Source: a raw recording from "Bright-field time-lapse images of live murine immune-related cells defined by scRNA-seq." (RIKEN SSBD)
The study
Single live mouse cells were filmed in bright field (Nikon Ti2-E, 20x objective), then isolated by an automated cell picker and profiled by single-cell RNA sequencing, which gave each cell its type. One set covers three cell lines (T cell, leukemia, hematopoietic progenitor); the other covers primary peripheral blood mononuclear cells (CD4+ T, CD8+ T and B cells).

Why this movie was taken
It is one of many recordings in the primary blood set, collected to pair each cell's label-free images with its sequenced identity; it was not chosen for any event. The cell is a primary CD4+ T cell. No treatment, stimulus or control is recorded; medium, temperature and substrate are unknown. There is one greyscale transmitted-light panel at one focal plane, with no reporter: brightness is optical contrast and depends on focus. 30 frames, 1 min apart, 0 to 29 min. The field is 32 x 32 µm, enlarged 4x (bicubic) from 100 x 100 px, so 0.08 µm per pixel as shown but 0.32 µm originally; contrast is fixed and no frames were dropped or averaged. The crop appears to be re-centred on the cell (inferred), so travel across the dish cannot be read.

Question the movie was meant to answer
What do the outline, size and internal texture of this cell look like over 29 min, and do they change?

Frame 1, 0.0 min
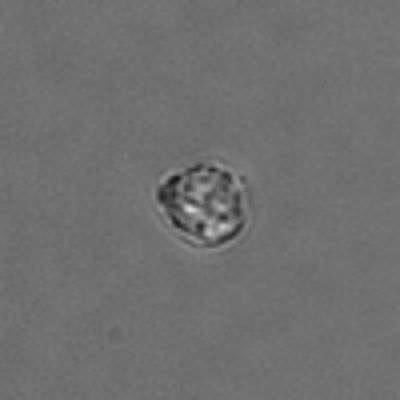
A primary CD4+ T cell from mouse blood is a small, mostly quiescent helper lymphocyte: a large nucleus packed with heterochromatin, a thin shell of cytoplasm holding a few mitochondria and the centrosome, and a cortex of actin and myosin under a membrane folded into microvilli. In other work, such cells circulate as near-spheres, held round by cortical tension. When chemokine or adhesion signals break that symmetry, actin pushes out a leading edge and myosin gathers organelles into a rear uropod. Antigen stimulation would instead enlarge the cell over many hours. With no stimulus recorded here, the recording probes baseline behaviour: whether outline, size and texture hold steady in a cell later identified by its RNA.

The cell is now about 7 µm across, the size of an unactivated lymphocyte, with a continuous boundary and no large blebs, so it looks intact. It is not quite round: one side tapers to a blunt, dense corner, probably where cytoplasm and organelles collect beside an off-centre nucleus. That could be an early protrusion, a small uropod or a fixed asymmetry, and one frame cannot say which. The coarse mottling inside probably combines chromatin clumps, mitochondria and surface folds, which unlabelled optical contrast cannot separate.

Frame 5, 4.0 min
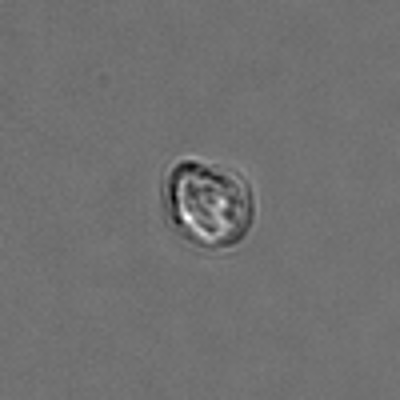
The T cell is reshaping its surface from minute to minute without growing, and it is also travelling. Relative to a small particle and the fixed background it has moved about 20 µm in four minutes, roughly 5 µm/min along a nearly straight path. The blunt corner is gone by 1 min and the cell is oval. At 2 min it is a wedge with a point on the opposite side, and that point blunts over the next two minutes into a smooth, rounded margin. Width stays near 7 µm, which argues against swelling or shrinkage.

Local actin pushing and myosin contraction against cortical tension could make and withdraw such a protrusion within minutes. The point lies beside the path, not ahead, so it is not obviously a driving front. The travel could be crawling, swimming or passive drift along the dish. A 7 µm cell rolling without slip at this speed would turn about 80° a minute, so new profiles may also be rolled into view. The flank that keeps a dense edge lies beside the path, near the axis of such a roll, so its steadiness does not rule rolling out. A fixed asymmetry or stable uropod at the original corner looks less likely. The mottling rearranges too, but rolling or focus shifts could produce that without organelles moving.

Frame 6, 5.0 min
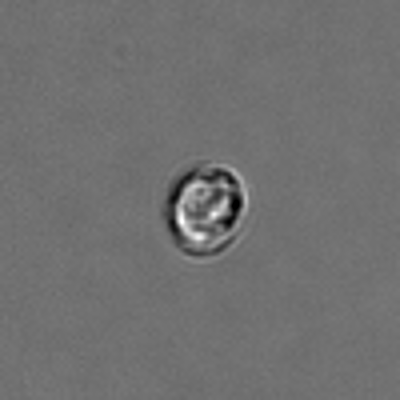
The T cell has become a smooth oval about 6 by 7.5 µm, with its long axis turned through a large angle in one minute. Its footprint is about the same, so this is probably a redistribution of a similar cell volume, with no sign of swelling or blebbing. Cortical contraction could pull in one axis while cytoplasm flows along the other.

Rolling now deserves more weight. The cell has moved another 3 to 4 µm past the fixed background, enough to turn it by up to about 55° if it rolls without slip. The smooth, organelle-poor crescent has shifted around the margin, and a dense patch has appeared on the flank it previously occupied, as if both had turned with the cell. The original flank stays dense, however, so a simple in-plane turn does not explain everything; rolling combined with deformation is probable. The mottled central body now looks rounder and bounded by a smoother edge, perhaps the nucleus in a new orientation, although focus could also alter that edge. No lasting leading edge or uropod is evident.

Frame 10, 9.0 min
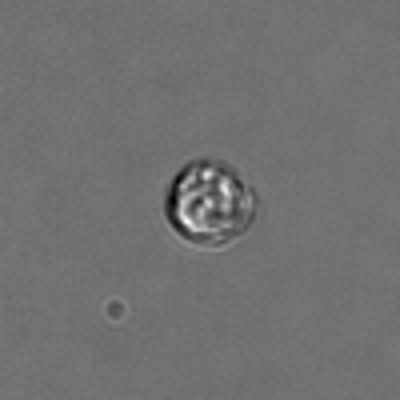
The T cell keeps deforming at near-constant size while it travels, having covered about 18 µm more in four minutes in nearly the same direction. From the 5 min oval it becomes angular at 6 min, rounds up at 7, stretches to about 8 µm with a small pale nub at 8, and is near-round again, about 7 µm across, at 9. The blunt point at 6 min, the thin crescent at 7, the nub and the current crescent all lie on one flank, while the opposite flank is dense except at 8 min.

Both flanks lie beside the path. Actin may be pushing thin, organelle-poor cytoplasm out on one side for cortical tension to retract, which would be a weak polarity directed across the path and not along it. A cell rolling forward would also keep these two flanks near its axis of rotation, so their persistence cannot separate the two readings. No stable leading edge has formed, although the cell advances steadily, so crawling on a mature front is unlikely. The fainter contrast at 8 min could mean brief flattening or a focus shift, so the changing mottling does not establish organelle movement.

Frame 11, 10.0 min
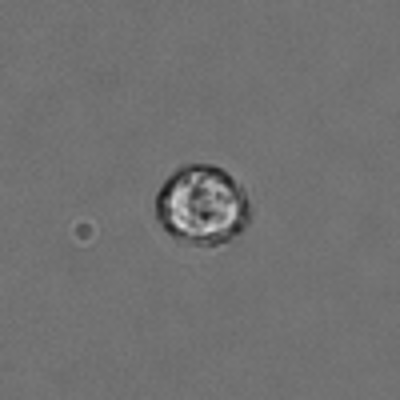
The T cell is a broad oval of about 7.5 by 6.5 µm, slightly shortened along its path, and it has moved on another 7 µm in this minute. Its projected area is unchanged within error, so cortical tension is probably still rebalancing a similar cell volume, with no sustained elongation in the direction of travel.

The thin crescent seen at 9 min has not simply disappeared: a faint, uneven fringe remains outside the dense rim on that flank and now continues around the adjoining margin toward the leading side. Small actin-driven ruffles or folds would fit, but a slight roll could expose the same margin. There is still no stable leading edge or uropod.

The interior now appears as a rounded body inside a nearly continuous dense rim. The nucleus may fill much of it, but the rim and mottling changed together, so a height or focus shift is a simpler explanation than wholesale organelle movement or chromatin remodelling.

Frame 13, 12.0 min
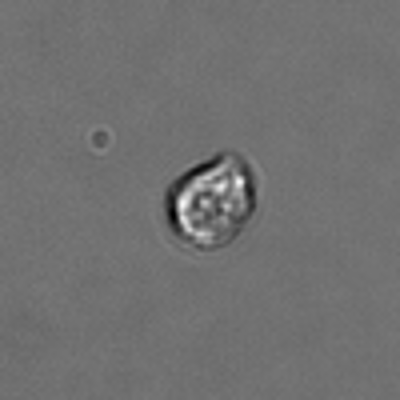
The T cell has broken its rounded shape more strongly than before, drawing its trailing side into a point. At 11 min it is a compact oval, about 6.5 to 7 µm across, with the frayed fringe drawn in or turned out of view. One minute later it is a teardrop about 8 µm long, slightly indented beside the tip. That indentation favours active deformation over rolling of a convex body: probably cortical contraction squeezes that shoulder while actin or cytoplasmic flow fills the tip.

A particle that moves exactly with the fixed background is left about 7 µm farther back over two minutes, so it is the cell that advances, at 3 to 4 µm/min. The tip points backward and to one side of this path, while the broad end, with a thin, smooth margin, leads. That arrangement fits a small uropod behind a weak front, but a piece of cortex tethered or dragged behind a drifting cell would look similar. Whether the point persists will help test for polarity. The mottling is coarser, though thickness or focus could cause this.

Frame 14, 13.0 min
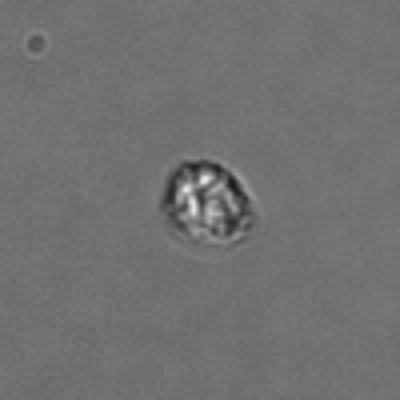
The T cell has pulled its trailing point back within a minute while jumping forward about 9 µm, more than twice its step in the minute before. The tip was therefore not a stable uropod. The outline is now a low dome about 7 µm across, and the former tip end is a blunt, dense cap. Myosin contraction of a rear, helped by cortical tension, would draw the tip's cytoplasm into the body as the cell advances; release of a weak attachment by a cell being carried along would also fit.

The leading end keeps a pale, thin margin, now uneven and folded at one corner, where actin ruffling is plausible. That margin has outlasted the tip and faces roughly forward, giving modest support for a weak front on this side, although a tilt of the cell could also hide the tip and expose the fringe.

The particle has stayed fixed against the background, so the displacement belongs to the cell. In other work, human naive CD4+ T cells move at about 6 µm/min when swimming without adhesion and about 14 µm/min when crawling [PMC10562802], so a single step cannot say which is happening here. The mottling has become streaked, but folding, tilt or focus could cause this.

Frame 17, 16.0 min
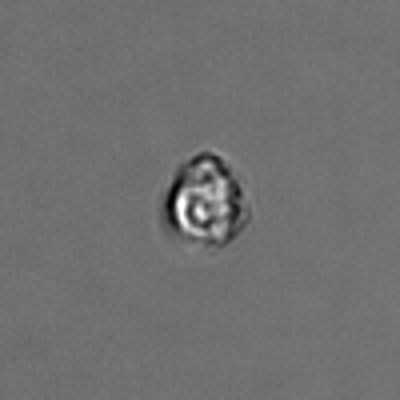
The T cell is again breaking its round shape and recovering it within minutes as it travels about 20 µm farther at 6 to 7 µm/min, and its thin margin does not stay in one place. It rounds up to about 7 µm at 14 min, lengthens at 15, and by 16 is a pear about 7.5 by 6 µm. The tapering end lies on the trailing side, as the tip at 12 min did, so the rear may repeatedly be drawn out, although rolling could bring up a similar profile.

The pale margin I read at 13 min as a weak front now looks less convincing: that leading end is smooth and dense-rimmed by 15 min, while a 1 µm pale nub appears on a flank beside the path. The nub is gone a minute later, leaving a thin fold lower on that side. It could be a ruffle or a small bleb, either probably drawn back by the actin cortex. The cell keeps its heading while these sites change, so no single visible protrusion is steering it.

A ring-like texture fills the broad end, perhaps over the nucleus, but the sharper contrast could reflect thickness or focus.

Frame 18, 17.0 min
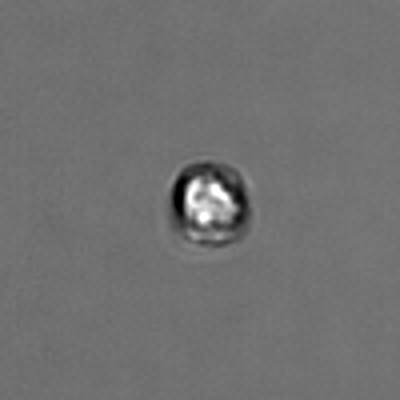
The T cell has pulled in its trailing taper within a minute and rounded up, now about 6.5 by 7 µm, while advancing about another 6 µm. As at 13 min, a rear point has shortened during continued travel, fitting a cortex whose tension quickly overcomes local deformations. The smaller footprint and stronger edge contrast fit a cell that has become taller at the same volume, though a focus change would also raise contrast, so volume loss is not implied.

A pale band about 1 µm deep now caps the end opposite the former taper, set off from the mottled body by a dense line. This end leads the cell along its path. It is probably thin, organelle-poor cytoplasm beside the nucleus, pushed there as the taper contracted, or a broad ruffle. Because this is also the end that carried the pale margin at 13 min, a weak axis may recur along the direction of travel, though not persist. A second pale shoulder near the former tip argues against one committed front, and rolling could still expose either. The ring-like texture has gone, so it was not a fixed view of the nucleus.

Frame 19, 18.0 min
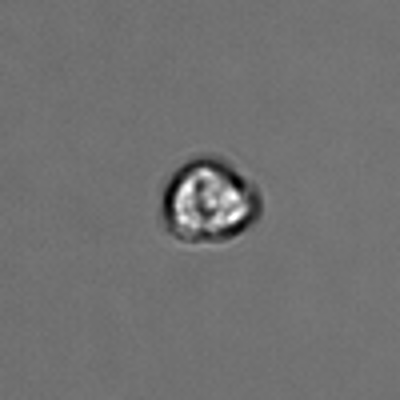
The T cell has broken symmetry again within a minute, this time spreading sideways, almost at right angles to the axis I suggested at 17 min. It goes from a near-round 6.5 by 7 µm to a rounded triangle about 8 by 7 µm, with a blunt cap about 1 µm deep on one flank. A small notch separates the cap from the dense rim, as if thin cytoplasm were pushed past a tighter band of cortex. An actin-driven lobe or a small pressure-driven bleb would both fit. The cap lies close to the second pale shoulder seen a minute ago, so it may have grown from it.

The broad pale band has shrunk to a patch at one corner, beside a shallow dent. This weakens the recurring axis and favours shifting, competing protrusions, although rolling could also hide the band. The larger footprint and softer contrast suggest the cell has flattened, or that focus has changed, rather than grown. A curved dark feature now crosses the interior, possibly a nuclear fold or a surface groove.

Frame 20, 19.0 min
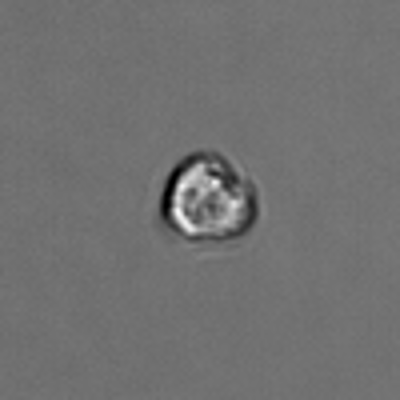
The T cell has kept its side lobe rather than withdrawing it, and the lobe is now merging with the body. The cell remains about 7.7 by 7 µm, so cytoplasm is being redistributed without clear growth. The thin cap has become a broader, rounded shoulder whose interior is continuous with the body, as if cytoplasm has flowed in behind it. The notch at its upper base persists, and a dense, irregular band now runs inward beside it, probably a membrane fold or a locally contracted band of cortex.

Because the notch and the dense opposite flank both hold their places, deformation explains this minute better than a large roll. Persistence slightly favours an actin-supported lobe, though a small bleb could also last this long.

The pale corner patch is gone, leaving a flat, slightly concave margin. A faint line about 1.5 µm outside it could be a very thin lamella or just a diffraction fringe. The curved interior feature has broken into softer patches, so a stable nuclear fold is unlikely, although focus may have changed.

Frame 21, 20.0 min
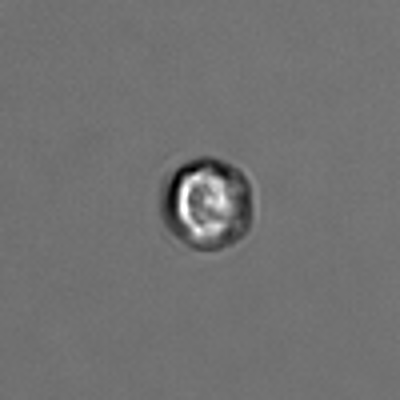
The T cell has rounded up again, absorbing its side lobe rather than turning it into a front. The triangle has become a nearly round cell about 7 by 7.5 µm, the notch has closed, and the flat, concave margin now bulges outward. Cortical tension probably evened out the surface, with cytoplasm displaced from the lobe helping to fill the concave side at little change in volume.

The former lobe survives as a mottled band 1 to 1.5 µm deep along its flank, between the inner body and the outer edge. It is probably cytoplasm with folded membrane beside the nucleus, since the dense opposite flank keeps its place, though a partial roll could contribute. The lobe therefore lasted about two minutes, which fits either a weak actin protrusion or a bleb being drawn back.

The faint outer line is gone and a thin halo now surrounds most of the cell, so a diffraction fringe looks likelier than a lamella. The bright ring around a smaller grey centre may likewise reflect greater height or a focus shift, rather than nuclear change.

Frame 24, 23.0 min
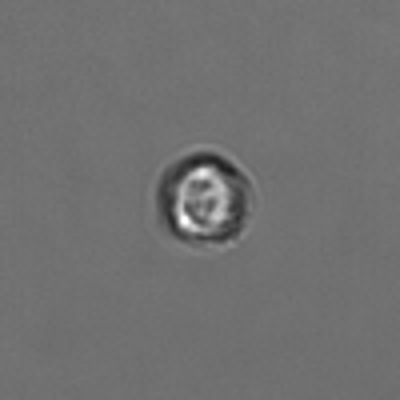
The T cell briefly reactivates the flank that carried the side lobe, then draws it in again. It stretches into a tilted oval about 8 by 7 µm at 21 min. By 22 min the body has rounded up, and a pale, ragged veil about 1.5 µm deep extends from that flank. A minute later the cell is about 7 µm across, with only a faint line along the flank and a beaded fringe at its lower corner.

The veil's uneven texture favours a thin actin ruffle over a smooth pressure-driven bleb, probably pulled back as protrusion stalled and cortical tension recovered. At 20 min I treated the lobe as absorbed, but this flank seems to have stayed prone to protrusion, so weak polarity there is again plausible. Partial rolling could still expose and hide the veil.

A ring about 4 by 5 µm now encloses the mottled centre. It may trace the nucleus, but the rounded cell could also focus light this way.

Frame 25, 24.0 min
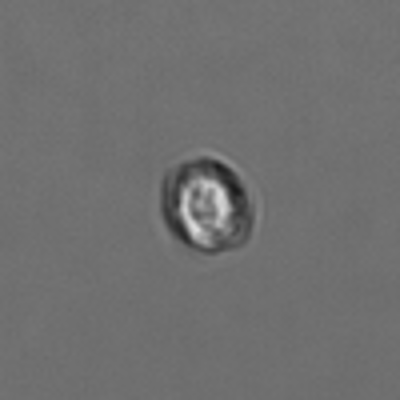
The T cell is pushing out again at the same side, and the site of the beaded fringe has become a smooth, rounded lobe about 1 to 1.5 µm deep. In this minute the cell also moves about 10 µm, one of its longest steps so far, with the lobe on the leading side of the path. The body has lengthened from nearly round to about 8 by 6.5 to 7 µm, so it is probably redistributing cytoplasm rather than growing. Cytoplasm may have filled folded membrane beside that corner. The smooth edge would fit a small bleb, but the grey, textured interior and earlier ragged veil also fit an actin-supported lobe.

The lobe's place near the front modestly supports weak polarity, with this flank more easily deformed than its neighbours. One long step with a forward lobe does not show that the lobe drives the movement. The opposite flank now shows a doubled edge, probably a membrane fold or thin shelf, so activity is not confined to one front, and a roll during so long a step could contribute to both changes.

The inner ring persists but has stretched along the cell's axis. The nucleus may be deforming with the body, although the reshaped cell would also focus light differently.

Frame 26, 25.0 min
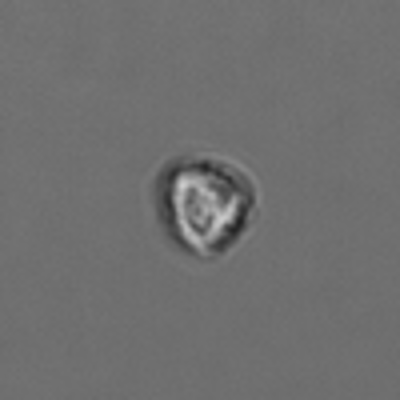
The T cell has withdrawn its rounded lobe within a minute and is now active on both sides of that corner, so its protrusions remain short-lived and do not build one front. The lobe's corner is now a straight, dense margin, and the cell has become a blunt shield tapering to that end, about 8 µm each way including its faint fringes. Cortical contraction probably flattened the corner and pushed cytoplasm toward the broad end, where a pale cap about 1 µm deep lies outside a dense band on the adjoining shoulder.

The doubled edge on the opposite flank has softened into a wider grey veil, which fits a thin fold or ruffle spreading. Because it stayed in place while the lobe vanished, a simple in-plane turn is unlikely, though tilt could contribute. The lobe's loss weakens the weak polarity I favoured at 24 min.

The inner ring has become an angular V, broken beneath the cap. The nucleus may be indented, but a ring that follows the outline this closely could be mostly optical.

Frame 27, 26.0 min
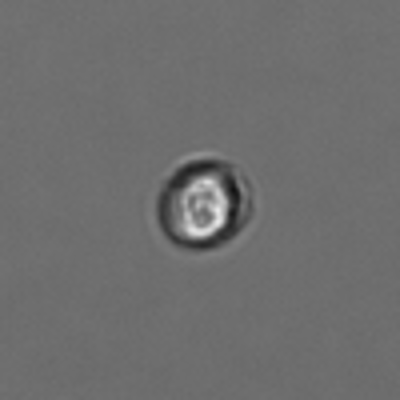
The T cell has rounded up again within a minute, ending most of its surface activity but keeping one thin protrusion. The tapered end is now a smooth curve, the veil on the flank opposite the cap has gone, and a thick, even rim encloses a body about 6.5 to 7 µm across. Cortical tension probably pulled in the taper and flattened the folds. The smaller footprint and stronger edge contrast fit a taller cell of similar volume, though focus could contribute.

The pale cap survives as a crescent about 1 µm deep, still outside a dense band but now farther down the side. A faint line runs along it, suggesting layered membrane folds or a ruffle rather than a smooth bleb. The protrusion may have spread sideways, but a modest turn of the cell would also carry it there.

The inner V has become a closed oval ring, much as when the cell rounded at 23 min. The nucleus could be springing back, but a ring that repeatedly follows the outline still looks at least partly optical.

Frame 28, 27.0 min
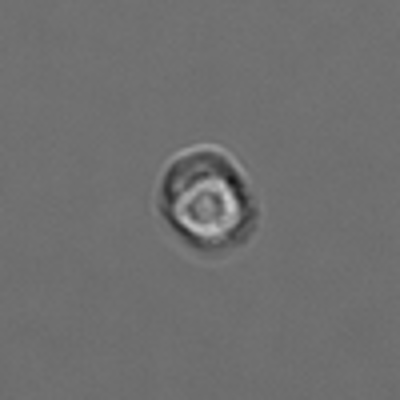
The T cell has broken its round shape again, this time with a broad dome rather than a thin fringe. The dome is about 2 to 2.5 µm deep, and the cell is now about 8 by 7.5 µm. It lies on the trailing side as the cell advances about another 9 µm. The dome is grey and textured, with a dense arc at its base and a small step in the outline at one shoulder. That suggests cytoplasm, perhaps with organelles, pushed past a tighter band of cortex while the nucleus sits toward the leading end, an arrangement that resembles a brief, blunt uropod. Contraction-driven flow or actin pushing would fit, though tilt or rolling could also expose this end.

The pale crescent has shrunk to a small flap farther around the same side, continuing its shift since 25 min. The dense flank beside it has barely moved, which argues against an in-plane turn but less against rolling forward, because that flank lies beside the path. A fold travelling along the surface remains plausible.

The inner ring, about 5 µm across, does not extend into the dome. It may partly mark the nucleus, although the softer contrast suggests height or focus changed too.

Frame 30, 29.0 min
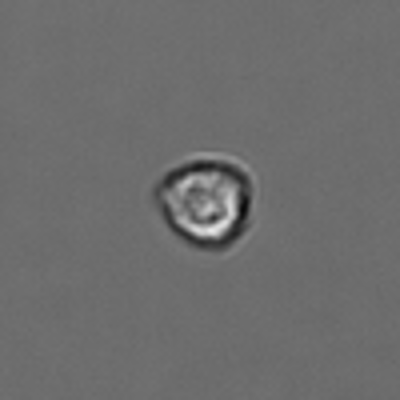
The T cell has pulled in its broad trailing dome within a minute, advancing only about 3 µm as it does so, then moves about 10 µm while deforming elsewhere. At 28 min it is nearly round, 7 to 8 µm across, with a small fold inside the rim where the dome stood. Cortical tension probably drove the dome's cytoplasm back around the nucleus. By 29 min it is a rounded triangle about 8 by 7 µm, with a blunt corner near the shoulder that carried the step at 27 min. Local actin pushing or uneven contraction could make that corner; tilt could contribute.

The small flap became a grey veil farther around the margin, then disappeared, which fits a travelling fold being absorbed or turned out of view. The inner ring has become smaller and patchier, so its value as a nuclear outline remains uncertain.

Over 29 min the cell moved about 175 µm at a mean 6 µm/min along an almost straight path while repeatedly reshaping, without sustained blebbing or a lasting front. Such straightness without a stable front points toward passive drift or rolling, with swimming or weak crawling possible. Its apparent footprint is about a seventh larger in the last ten minutes than in the first ten, but fine detail faded over the same period, so focus may account for it and growth is not shown. Nor is activation.

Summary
A CD4+ T cell's shape reflects a balance between actin and pressure pushing the membrane out and cortical actomyosin tension rounding it up; that mechanism is known from other work and is not labelled here. This cell, 7 to 8 µm across, repeatedly left and regained a near-round shape while travelling about 175 µm in 29 min past the fixed background and two particles that kept their place in it. Its mean speed was about 6 µm/min and its path almost straight. Its blunt corner was gone by 1 min, a point came and went by 4, and it became a smooth oval at 5. It drew its trailing side into a teardrop at 12 min and retracted it at 13, then tapered behind at 16 and rounded at 17. A side lobe grew at 18–19 min and was absorbed by 20. The same flank put out a ragged veil at 22 and a lobe at 24, lost at 25. A broad trailing dome at 27 min was gone at 28, and a new blunt corner stood at 29. No protrusion matured into a stable front or uropod, so the steady travel is probably not crawling on a mature leading edge; passive drift, rolling or swimming would fit better.

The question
The movie answers this partly. Outline is answered best: it changes within single minutes, between near-round (14, 20, 28 min), teardrop (12), rounded triangle (18, 29) and oval (5, 24), although rolling probably contributes. Size is less clear. Projected width stays mostly 6–8 µm, but the apparent footprint is about a seventh larger in the last ten minutes than in the first ten. Fine interior detail faded over the same period, so defocus may explain it; height, and therefore volume, is unmeasured. Texture is answered poorly. The 0 min frame shows a thin, broken rim and coarse mottling, whereas 10, 18 and 29 min show a thicker rim around a brighter interior. Height, rolling or focus could produce this, so organelle or chromatin rearrangement is not shown.

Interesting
1. The cell kept nearly one heading for 29 min although its protrusions changed place. Confidence in the displacement is high, barring stage creep if the fixed marks belong to the optics; confidence in its cause is low. Another CD4+ T cell in this dataset, round throughout, travelled about as far and as straight, which shows that a front is not needed. A deforming CD8+ T cell from the same plate hardly moved, so reshaping alone does not cause travel. In other work, non-adherent human naive CD4+ T cells swim at about 6 µm/min and crawl at about 14 [PMC10562802]. Inert cell-sized beads in the same well, with interference reflection imaging of contact, would separate drift, swimming and crawling.

2. Points, lobes and domes mostly lasted one to two minutes (12–13, 18–20, 27–28 min), and those at 12, 16 and 27 min lay on the trailing side. Cortical tension may overcome weak actin pushing before polarity locks in, or a weak rear may form and collapse. I am fairly confident of the timing and unsure of the cause. Faster imaging with LifeAct, plus myosin (para-nitroblebbistatin) or Arp2/3 (CK-666) inhibition, would test it.

3. One flank protruded repeatedly (18–19, 22, 24 min), which could mark a locally weak cortex. Confidence is low: it lies to the side of the path, where a rolling cell's surface changes least. Labelled centrosome and 3D tracking of surface marks would show whether the same cortex recurs.

4. An inner ring rounded and stretched with the outline (23–26 min) yet stayed out of the dome at 27. The nucleus may deform with the cell and spring back. Confidence is low, since the ring could be lensing. A live DNA dye with focal stacks would decide.

